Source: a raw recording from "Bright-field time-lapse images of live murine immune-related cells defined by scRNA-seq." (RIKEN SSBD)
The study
The depositors filmed single live mouse cells in bright field, isolated each with an automated cell picker and profiled it by single-cell RNA sequencing, which gave its type. One set covers three cell lines (T cell, leukemia, hematopoietic progenitor); the other covers primary peripheral blood mononuclear cells (CD4+ T, CD8+ T and B cells).

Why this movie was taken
It is one of many single-cell recordings in the blood-cell set, made to pair label-free images with sequencing-defined types; it was not chosen for an event. It shows one primary CD4+ T cell. No treatment, stimulus or control is recorded; medium, temperature and substrate are unknown. Nikon Ti2-E inverted microscope, 20x objective, transmitted light, one focal plane. There is no fluorescent marker: grey level is optical contrast and depends on focus. 30 frames, 1 min apart, 0 to 29 min. The field is 32 x 32 µm, enlarged 4x (0.08 µm per pixel as shown), with fixed contrast and no frames dropped or averaged. The crop appears re-centred on the cell in each frame (inferred), so travel across the dish cannot be read.

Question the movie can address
What do the outline, size and internal texture of this cell look like over 29 min, and do they change?

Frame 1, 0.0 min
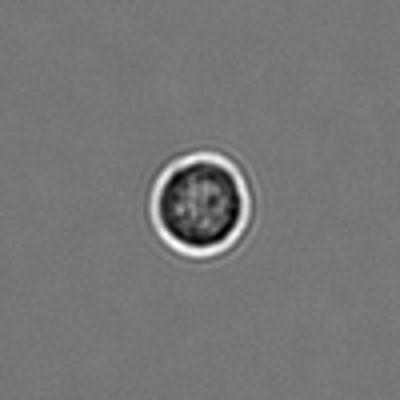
This CD4+ T cell looks like a small, rounded lymphocyte at rest, with no polarity at this moment. In resting T cells generally, a nucleus packed with condensed chromatin fills most of the volume, leaving a thin rim of cytoplasm with a few mitochondria. A cortex of actin and myosin lies under a membrane folded into microvilli, and its tension keeps an unattached cell round. When chemokine, adhesion or antigen-receptor signals arrive, T cells elsewhere reorganise that cortex within minutes, sending out a leading edge and trailing a uropod, or spreading on a surface. Activation enlarges the cell only over many hours, so growth is not expected in 29 min.

Here the cell body is nearly circular, about 6.5 to 8.5 µm across depending on where in the refractile rim its edge is placed, and it has no lamellipodium, uropod or bleb. That is close to the roughly 6.7 µm implied by the mean volume of non-activated mouse blood CD4+ T cells, about 156 fL (PMC5532204). Two stretches of its margin are gently flattened and it is about 5% longer than wide, so the cortex is already not perfectly even. The intact outline suggests a cell that is loosely attached and probably alive, though one frame cannot prove viability. The mottled interior probably combines chromatin clumps with overlying organelles, which cannot be told apart without a label, and its contrast depends on focus. The recording now tests whether this unstimulated-looking cell holds its shape, size and texture, or begins to polarise, bleb or swell.

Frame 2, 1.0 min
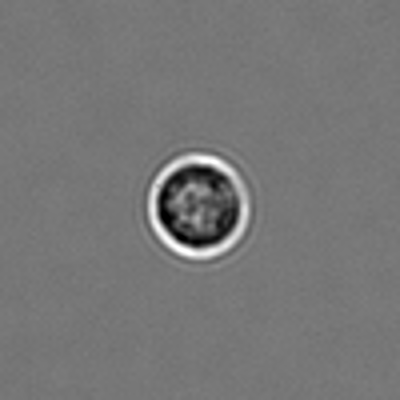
The CD4+ T cell keeps its rounded, unpolarised form while its interior is rearranged relative to the imaging plane. Its diameter is unchanged within the uncertainty of the rim, and no lamellipodium, uropod or bleb has formed, so the cortex still seems to be under even tension, with no sign of swelling.

Inside, the dark spot and pale patches seen a minute ago no longer match: the cell now shows a broader pale central region with small dark spots in different places. Condensed chromatin in a resting nucleus would not be expected to reorganise this completely in a minute. More probably, the loosely held cell rolled or turned, bringing other parts of its nucleus and organelles into view. Mitochondria and vesicles shifting in the thin cytoplasm could contribute, and a slight focus change could also alter the pattern. Two frames cannot separate these, so the new texture is not evidence of activation.

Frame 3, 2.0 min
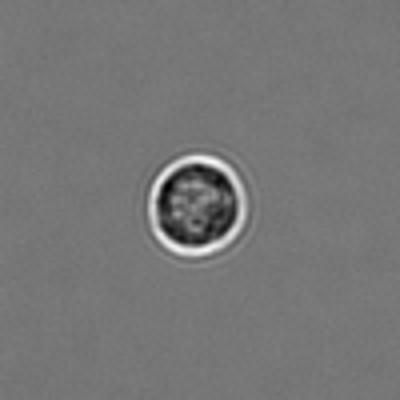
The CD4+ T cell stays round and unpolarised, and its interior has changed pattern again within a minute. The pale central region persists, but its patches are arranged differently, and a small dark spot ringed by paler material now lies off-centre. A second reshuffle under a nearly constant outline fits continued turning of a loosely held cell, though no single feature can be followed well enough to give a direction. Organelle movement in the thin cytoplasm remains possible. The spot could be a vesicle, a granule or a chromatin clump.

The cell looks a few percent narrower, but its rim and dark periphery have also lost contrast, so a small change in its height relative to focus explains this as well as real volume loss. One side of the margin is very slightly flattened, too little to call a protrusion or the start of polarity. The cortex therefore still appears to hold the resting, rounded shape.

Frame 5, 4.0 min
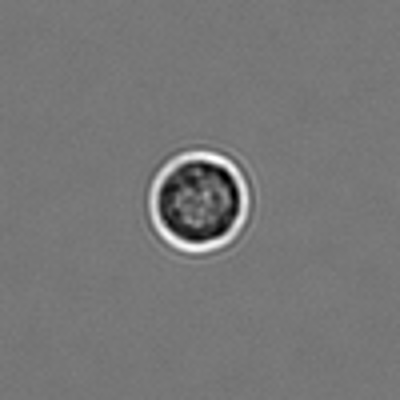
The CD4+ T cell keeps its size and rounded form, and between 3 and 4 min it appears to turn as one body. At 3 min a stretch on one side is flattened, with a corner at its end, and two dark spots lie inside on either side of the paler centre. By 4 min the dark spots sit about 65° further round, anticlockwise as viewed, and the irregularities of the outline match best at that same angle. Interior and margin moving together is what rolling or spinning of a loosely held cell should produce, and remodelling of chromatin would not. The flattened stretch is therefore probably carried round and not newly smoothed, although it is shallower at 4 min, so some relaxation of cortical tension or a tilt is also likely.

This strengthens turning as the main cause of the changing texture, at least for this minute; organelle movement and focus can still add to it. Neither the corner nor the flattening amounts to polarisation, because no side has extended and no bleb or tail has formed. The diameter has not fallen further since 2 min, which makes progressive shrinkage unlikely and favours focus as the reason for the earlier apparent narrowing.

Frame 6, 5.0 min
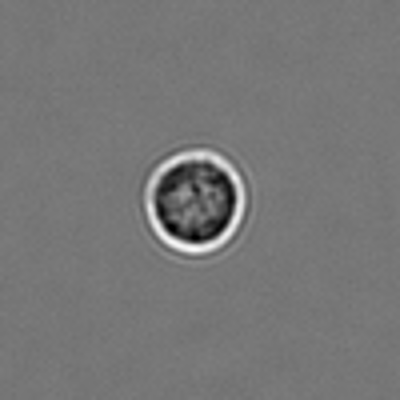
The CD4+ T cell remains rounded and unpolarised, but its margin is irregular in a new way: one stretch is now flattened and meets the neighbouring arc at a blunt corner. After a small turn the interior weakly resembles that at 4 min, while the outline does not, so this corner was probably not simply carried round in the plane of view as the one at 3 min seems to have been. A local difference in cortical tension or a membrane fold tilting into the outline could make it. The corner has not extended, so this is neither a bleb nor a leading edge.

Inside, a compact dark spot now lies near the centre between pale patches, and new dark clumps sit at the periphery; none can be matched securely to those at 4 min. Turning, perhaps with some organelle movement, still explains this better than chromatin remodelling. The rim is softer along the flattened side, which suggests a slight tilt or local height difference. The diameter is the same within the uncertainty of the rim, so there is no evidence of swelling or shrinkage.

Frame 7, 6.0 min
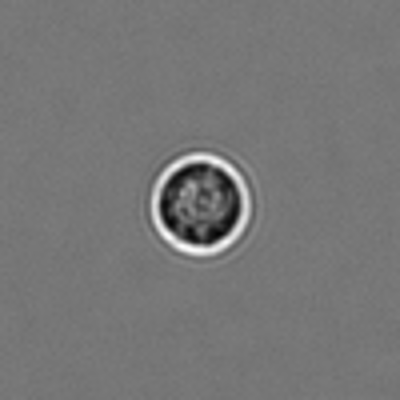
The CD4+ T cell has relaxed back to a smoother, rounder outline, so the flattening and blunt corner at 5 min were transient and did not start a protrusion. Only a slight flattening remains, on a different part of the margin. An irregularity that leaves one place and appears in another could be a surface fold carried around as the cell turns, or small shifts in cortical tension; minute-spaced frames cannot tell them apart. The diameter is unchanged, so there is still no sign of swelling or shrinkage.

Inside, the compact central dark spot has given way to a dark, ring-like pattern around a paler centre, with a separate small spot to one side and a pale wedge between dark clumps at the periphery. The ring could be a vesicle, a chromatin feature or overlapping structures seen slightly out of focus, so it should not be called a nucleolus. Continued turning remains the likeliest cause, with organelle movement possible.

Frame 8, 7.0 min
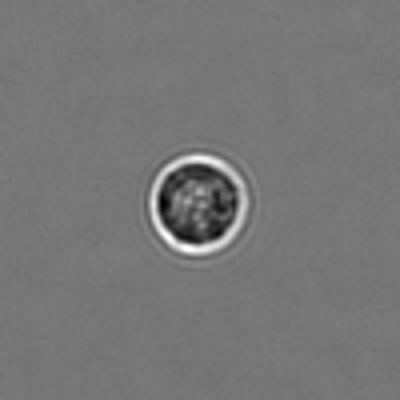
The CD4+ T cell stays round and unpolarised, and is close to its most circular so far, only about 2% longer than wide. One stretch is very slightly flattened and meets the next arc at a faint corner, milder than those at 3 and 5 min, and the rim is dimmer beside it. With no outward growth, this argues against an advancing leading edge or an expanding bleb. A surface fold or bump lying partly in the outline fits well, although a small local shift in cortical tension would look the same at one frame per minute.

Inside, the dark ring-like pattern has gone, so it was probably a passing overlap of structures rather than a stable body held in view. A dark, elongated clump now lies between the paler centre and the margin near the corner; chromatin or cytoplasmic organelles could produce it. The cell looks at most a few percent narrower, within the uncertainty of the rim, so volume loss is not shown.

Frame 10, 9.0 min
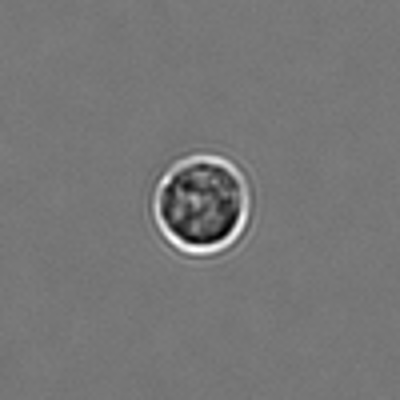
The CD4+ T cell bulges slightly at its margin and then relaxes, still without polarising. At 8 min the blunt corner seen at 7 min was more distinct, flattened on both flanks, with a compact dark clump directly beneath it. By 9 min the corner had gone, leaving a faintly oval cell with a small bright bead on a different part of the rim. The clump under the corner could be organelles or a lobe of the nucleus lying against the cortex, so the bulge may be a fixed feature that turned through the outline. A brief local contraction of the cortex would look similar. The bead is probably a small membrane fold or surface bump, and nothing extends from it.

The interior is now coarser, with broad dark bands between pale patches, and the clump cannot be traced into it. Turning remains the simplest explanation, though uneven rim contrast suggests that tilt or focus contributes. The cell is slightly narrower along one axis only, which fits a small change in shape or orientation better than volume loss.

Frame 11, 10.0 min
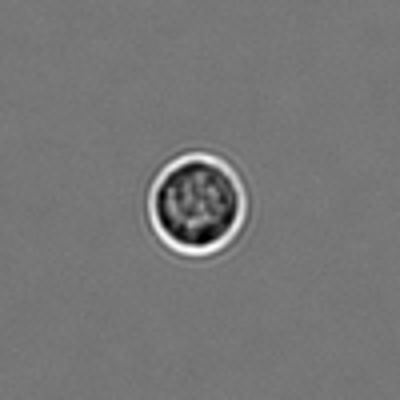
The CD4+ T cell has returned to a smooth, evenly bounded outline, so the bead on its rim at 9 min was short-lived in view and did not grow into a bleb or protrusion. A small membrane fold could have flattened back into the cortex, or turned out of the focal plane with the rest of the cell. The cell is still very slightly oval, without a front or tail.

The broad dark bands have given way to a finer mottling of pale patches, enclosed by a more continuous dark periphery, with a pale bar beside a dark clump near the margin. Turning still explains such a complete change best, and organelle movement may add to it. The cell looks a few percent wider than at 9 min, but its rim is also thicker and more even, so a changed height relative to focus is likelier than swelling. This recovery further weakens any case for volume loss.

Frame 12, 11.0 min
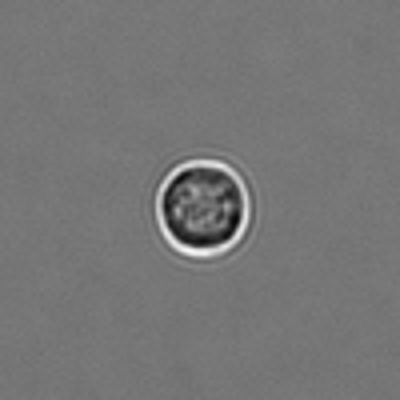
The CD4+ T cell stays rounded and unpolarised, and its slight widening at 10 min has reversed. It is now about 3% narrower at the outer edge of its rim, on both axes, but only about 1% narrower across its dark interior, and the rim is thinner and dimmer. A gain and loss of apparent size within two minutes, each time matched by rim contrast and mostly confined to the rim, fits a small change in height relative to focus better than swelling followed by shrinkage. One stretch of the margin is gently flattened and ends in a soft shoulder, milder than the corners at 5 and 8 min, and nothing extends from it.

Inside, the pale bar and the dark clump beside it are gone. A finely mottled, paler centre now sits within a broad dark border, with a small dark spot partly ringed by paler material to one side. The centre may be largely nucleus, but refraction at the curved cell edge also darkens the border, so it does not mark the nuclear boundary. Turning remains the likeliest cause of the new pattern, with focus and organelle movement possibly contributing.

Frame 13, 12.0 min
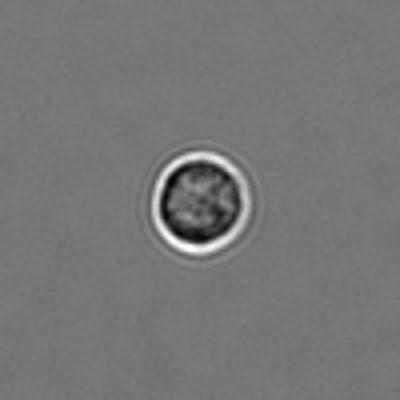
The CD4+ T cell flexes its margin again while staying unpolarised. Two gently flattened stretches now meet at a blunt corner with a dimmer rim, much like those at 3, 5, 7 and 8 min, and nothing extends from it. At 8 min a dark clump lay beneath the corner, but here a pale patch does, with a dark band deeper inside. That weakens the idea of a single dark body pushing out the cortex, unless this is a different corner. A surface fold turning through the outline, or local shifts in cortical tension, still fits.

The cell regains the apparent width it lost at 11 min. Most of the gain is in the thicker bright rim, and the dark interior widens by only a few percent, so focus height again explains it better than swelling.

The ringed spot is gone and the interior is lower in contrast, with a small dark spot near the centre. Turning plus defocus is likeliest, with organelle movement possible.

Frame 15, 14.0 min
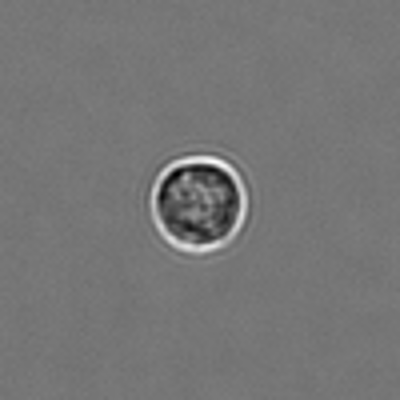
The CD4+ T cell rounds up over these two minutes and stays unpolarised. At 13 min it is about 7% longer than wide, its most elongated so far, with one flattened stretch close to where it was at 12 min and a softer corner beside it. By 14 min that side is rounded again and much of the elongation has gone, leaving a shallow flattening and a faint shoulder on another side.

For once, internal features may persist. At 13 min a dark clump has a small pale patch between it and the margin, and at 14 min a longer dark band with a pale strip outside it lies in nearly the same place. The coarse pattern of the whole interior also matches best with almost no turn, although the fine mottling does not carry over. If these are the same structures, the cell turned little in that minute. Local cortical relaxation would then explain more of the shape change than whole-cell rolling, which earlier notes favoured, and organelle movement or a slight tilt would account for the new mottling.

The rim is thinner and dimmer but the dark interior is about the same size, so swelling or shrinkage is not shown.

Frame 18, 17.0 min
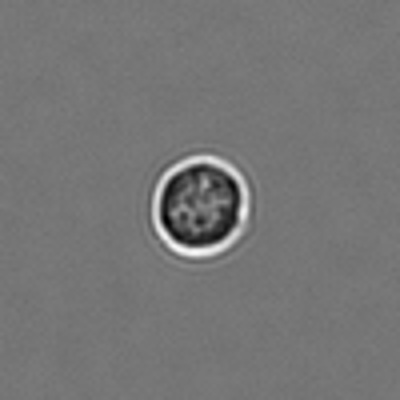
The CD4+ T cell keeps flexing its cortex without polarising. At 15 min one flattened stretch ends in a blunt corner, at 16 min the margin is smoother, and at 17 min a similar corner is back in nearly the same place. On another side, a slight dent now carries a bright bead on the rim, like a fainter version of the one at 9 min. It is probably a small membrane fold, since nothing extends from it.

The dark band that seemed to persist at 14 min is gone by 15 min, and 15 and 16 min do not match. Between 16 and 17 min, however, the broad pattern of pale patches keeps its orientation, although the fine spots change and two dark spots appear in the paler centre. The cell therefore turned little in that minute, yet the dent and corner formed. That favours a local change in the cortex or membrane over a fold carried round by a large turn; a slight tilt could still contribute. The cell is now about 8% longer than wide, but its dark interior is nearly unchanged in size, so swelling is not shown.

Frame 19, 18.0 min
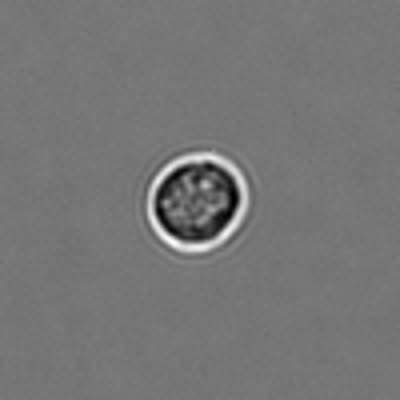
The CD4+ T cell becomes more oval, about 11% longer than wide and its most elongated so far, and still does not polarise. The bright bead at 17 min is gone, and a long stretch of margin is now nearly straight. The whole outline resembles that at 17 min turned roughly 15 to 20° clockwise as viewed, so the straight stretch is probably the dented side carried round and flattened further. The interior pattern supports a turn of the same size more weakly. The cell is a little longer along the oval and narrower across it, while its mean diameter is unchanged, which fits a change of shape and not swelling. Cortical tension along the straight side could produce this, as could a slightly oval cell tilting to show its longer profile.

A broad dark clump now lies just inside the straight stretch. It could be organelles or a nuclear lobe, but refraction at a flatter edge would also darken that side. The two central dark spots have gone, so organelle movement or focus also contributed. Neither end of the oval has become a front or a tail.

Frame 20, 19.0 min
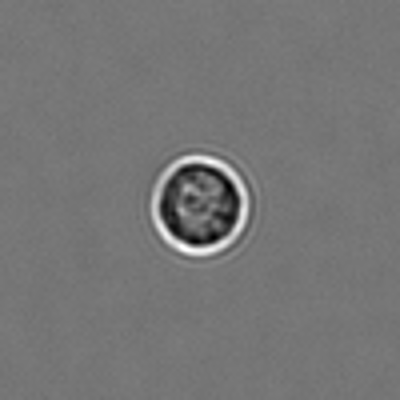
The CD4+ T cell rounds up again without polarising. The nearly straight stretch of margin at 18 min now curves smoothly, and most of the oval has gone: the cell is about 7% shorter along its former long direction and about 5% wider across it, while its mean diameter falls by only about 1%. Shortening one way and widening the other fits relaxation of the cortex, or a changed orientation, and not volume loss.

Dark material lies on the side that was straight, now as a wedge beside a pale patch. The rest of the interior does not match that at 18 min in this orientation, so the wedge need not be the earlier clump; organelles, a nuclear lobe or refraction remain possible. Elsewhere the pattern is new: a dark spot lies off-centre, partly ringed by paler material, and a dim crescent separates the paler region from the margin on one side. The crescent could be cytoplasm beside an off-centre nucleus, but focus could produce it too. A larger turn, with organelle movement, is plausible.

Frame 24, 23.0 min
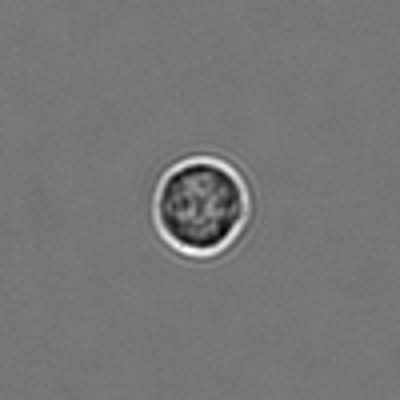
The CD4+ T cell keeps flexing its cortex on different sides without polarising. At 20 min a flattened stretch with a thick, bright rim and blunt ends has formed. It is rounded out by 21 min, when a flattening appears on nearly the opposite side, and that one is still there at 22 min. By 23 min it has gone, and a sharper corner with a dim rim and the straightest flank so far lies further round the same half of the cell. Local tension that builds and relaxes would fit, as would a surface fold carried round by turning; nothing extends as a bleb or leading edge.

The dark wedge at 19 min is lost by 20 min, so it was not a lasting landmark. Between 21 and 22 min, by contrast, much of the interior persists, including a pale bar near one margin, with a turn of only about 5 to 10°. The flattened side stays put over the same minute, so such a distortion can last at least that long on a cell that is hardly turning. By 23 min the mottling is new, with dark spots on either side of the centre, and the new flank arrives with it. Size stays within the uncertainty of the rim, so swelling or shrinkage is not shown.

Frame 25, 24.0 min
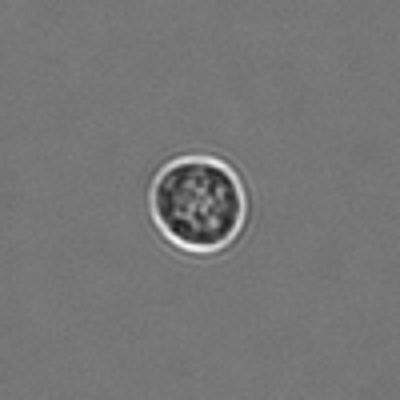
The CD4+ T cell has lost the sharp corner and straight flank seen at 23 min, so that angle was another short-lived distortion and not the start of a protrusion. The side that carried it is now smoothly curved, while a gentle flattening lies roughly a quarter of the way round the margin. The cell is now about 8% longer than wide, along a direction nearly at right angles to its longer axis at 23 min: about 6% shorter one way and about as much wider across it, with its mean diameter unchanged. That fits relaxation and re-tightening of the cortex, or a changed orientation, better than a change in volume. Neither end of the oval has formed a front or tail.

A dark, curved clump with a slightly paler core now sits just inside the flattened stretch. It could be clustered organelles, a vesicle or a nuclear lobe, and nothing at 23 min matches it securely. The two off-centre dark spots have given way to finer mottling, and the dark periphery is weaker and more broken. Turning with a small focus shift probably explains this, with organelle movement possible; it is not evidence of activation.

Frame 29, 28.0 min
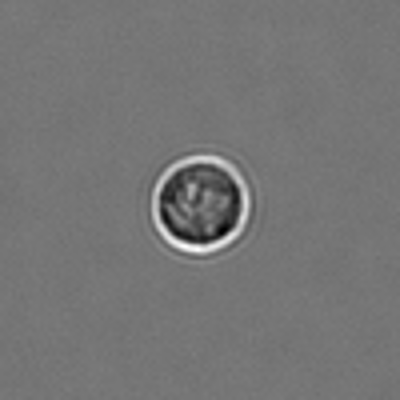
The CD4+ T cell distorts one side of its cortex over about two minutes, then rounds up without polarising. Its margin is nearly round at 25 min. At 26 min one side is flattened, with a blunt shoulder and, just beyond it, a compact bright bead on the rim, almost as strong as the one at 9 min. A similar flank and corner remain on that side at 27 min, but the rim there is dim and a pale patch replaces the dark material just inside. If this is the same feature, its shape outlasted its optical contrast, which fits a membrane fold or bump tilting through focus; local cortical tension could still have shaped it. By 28 min it has gone, with no bleb or leading edge.

The clump seen at 24 min cannot be followed securely. Fine mottling gives way by 28 min to a short pale bar and oblique pale streaks, probably nuclear or cytoplasmic structures brought into view by turning, with organelle movement possible. At 26 and 27 min the cell looks its smallest so far, about 7.1 µm across the brightest part of its rim against about 7.2 µm at 25 and 28 min. The dip is 1 to 2% and recovers within a minute or two, with the rim at its dimmest at 27 min, so focus explains it better than loss of volume.

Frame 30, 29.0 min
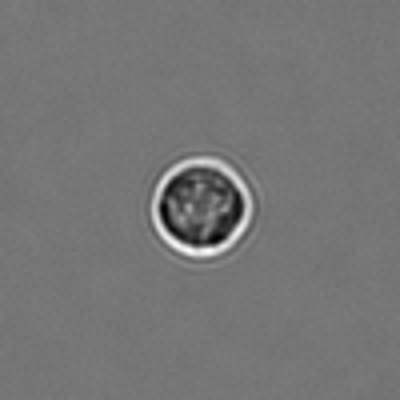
The CD4+ T cell ends the recording as it began, rounded in overall form and unpolarised, though its cortex has distorted once more. Two straightened stretches of margin now meet at a blunt corner where the outline was smoothly curved at 28 min. The cell is a few percent wider toward that corner, a change of shape too small to show swelling. A dark band lies beneath the corner, perhaps organelles or nuclear edge, but refraction could also darken it.

The short pale bar has given way to scattered pale spots, but the interior as a whole still matches that at 28 min after a turn of only about 10 to 15°. A pale streak and a dark clump near the margin are part of that match. Because the cell turned so little while the corner formed, a local change in cortical tension is now likelier than a fold carried round in the plane of view; a fold tilting into the outline is not excluded.

Over 29 min, the cell shows repeated small distortions and changing texture, but no sustained growth, blebbing or leading edge. It looks about 2% narrower in the last five minutes than in the first five, in step with a dimmer, thinner rim, so slow focus drift explains this better than shrinkage, though a very small volume loss cannot be excluded. This fits a loosely held resting lymphocyte, although shape alone cannot prove quiescence or viability.

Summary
This CD4+ T cell behaves like an unstimulated, loosely held lymphocyte whose cortex keeps it rounded while its surface and interior keep changing in view. In resting leukocytes, an actin-myosin cortex linked to the membrane by active ERM proteins helps maintain symmetry until chemoattractants break it (PMC7073024). Most human T lymphoblasts in suspension had polarised fully 15 min after adding the chemokine SDF-1 (PMC3131241).

Here the cell is nearly circular throughout, usually 2 to 6% longer than wide, reaching about 8% at 17 and 24 min and 11% at 18 min. Flattened stretches or blunt corners recur, mild at 0 min and clearest at 3, 8, 18, 23, 26–27 and 29 min, with rounder outlines between many of them. Small rim beads appear at 9, 17 and 26 min, then vanish. None becomes a bleb, leading edge or tail. Internal mottling is largely rearranged in most minutes. Between 3 and 4 min interior and outline both shift by about 65°, so the whole cell turned; a turn of about 15 to 20° fits 17–18 min. The interior is better preserved, with little turning, at 16–17, 21–22 and 28–29 min, and tentatively at 13–14 min. The cell ends unpolarised, with one corner.

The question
The movie answers this partly. It clearly shows a rounded cell, about 6.5 to 8.5 µm across depending on where the edge is placed, with no sustained polarisation, blebbing or growth; 0, 6, 19 and 29 min show this. Its size suits a non-activated mouse CD4+ T cell (PMC5532204). The outline does change briefly: it is even at 6 and 25 min, cornered at 8, 23 and 29 min and oval at 18 min. Outer width varies by about 7% over the movie but the dark interior by only about 4%. Between 10 and 12 min the outer edge loses and regains about 3% with rim thickness, so focus explains it better than volume change. A slow narrowing of about 2% accompanies a dimming rim, so true shrinkage is not shown, though a very small loss cannot be excluded. Texture changes clearly at 1 min and throughout; turning is supported in some minutes, but one unlabelled plane cannot separate out-of-plane turning, organelle movement and focus in the rest. Viability and quiescence are also unproven. Two other CD4+ T cells filmed in this set elongate to about 1.5 times their width or more, one with a large projection, so steady roundness is not a general feature of CD4+ T cells in this set.

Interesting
1. The texture usually becomes unmatchable within a minute, yet at 3–4 min it turns with the outline. Passive tumbling may suffice: for a free sphere this size in watery medium, thermal motion should give roughly 30 to 45° of rotation per axis per minute, less near a surface or if tethered. A round CD8+ T cell in the same set also shows apparent turns of up to about 65° in a minute. Confidence is good that the cell turns, moderate that this explains most of the change. Filming every second with a nuclear dye and a few surface beads would separate whole-cell rotation from organelle movement; fixed cells would show the passive component.

2. Blunt corners recur and disappear, and probably have more than one cause. Some irregularities are carried round with the cell (3–4 and 17–18 min). Others form while the interior hardly turns (16–17 and 28–29 min), which favours local cortical change, although a fold tilting into the outline is possible. Confidence is moderate. Fast three-dimensional imaging of membrane and F-actin, with and without myosin II inhibition, would test this; persistence in fixed cells would favour a fold.

3. Small bright rim beads appear at 9, 17 and 26 min, the last two beside a corner or dent. They could be membrane folds, clustered microvilli or tiny abortive blebs; confidence is low. Membrane-dye imaging at high resolution, paired with cortical actin, would distinguish these.

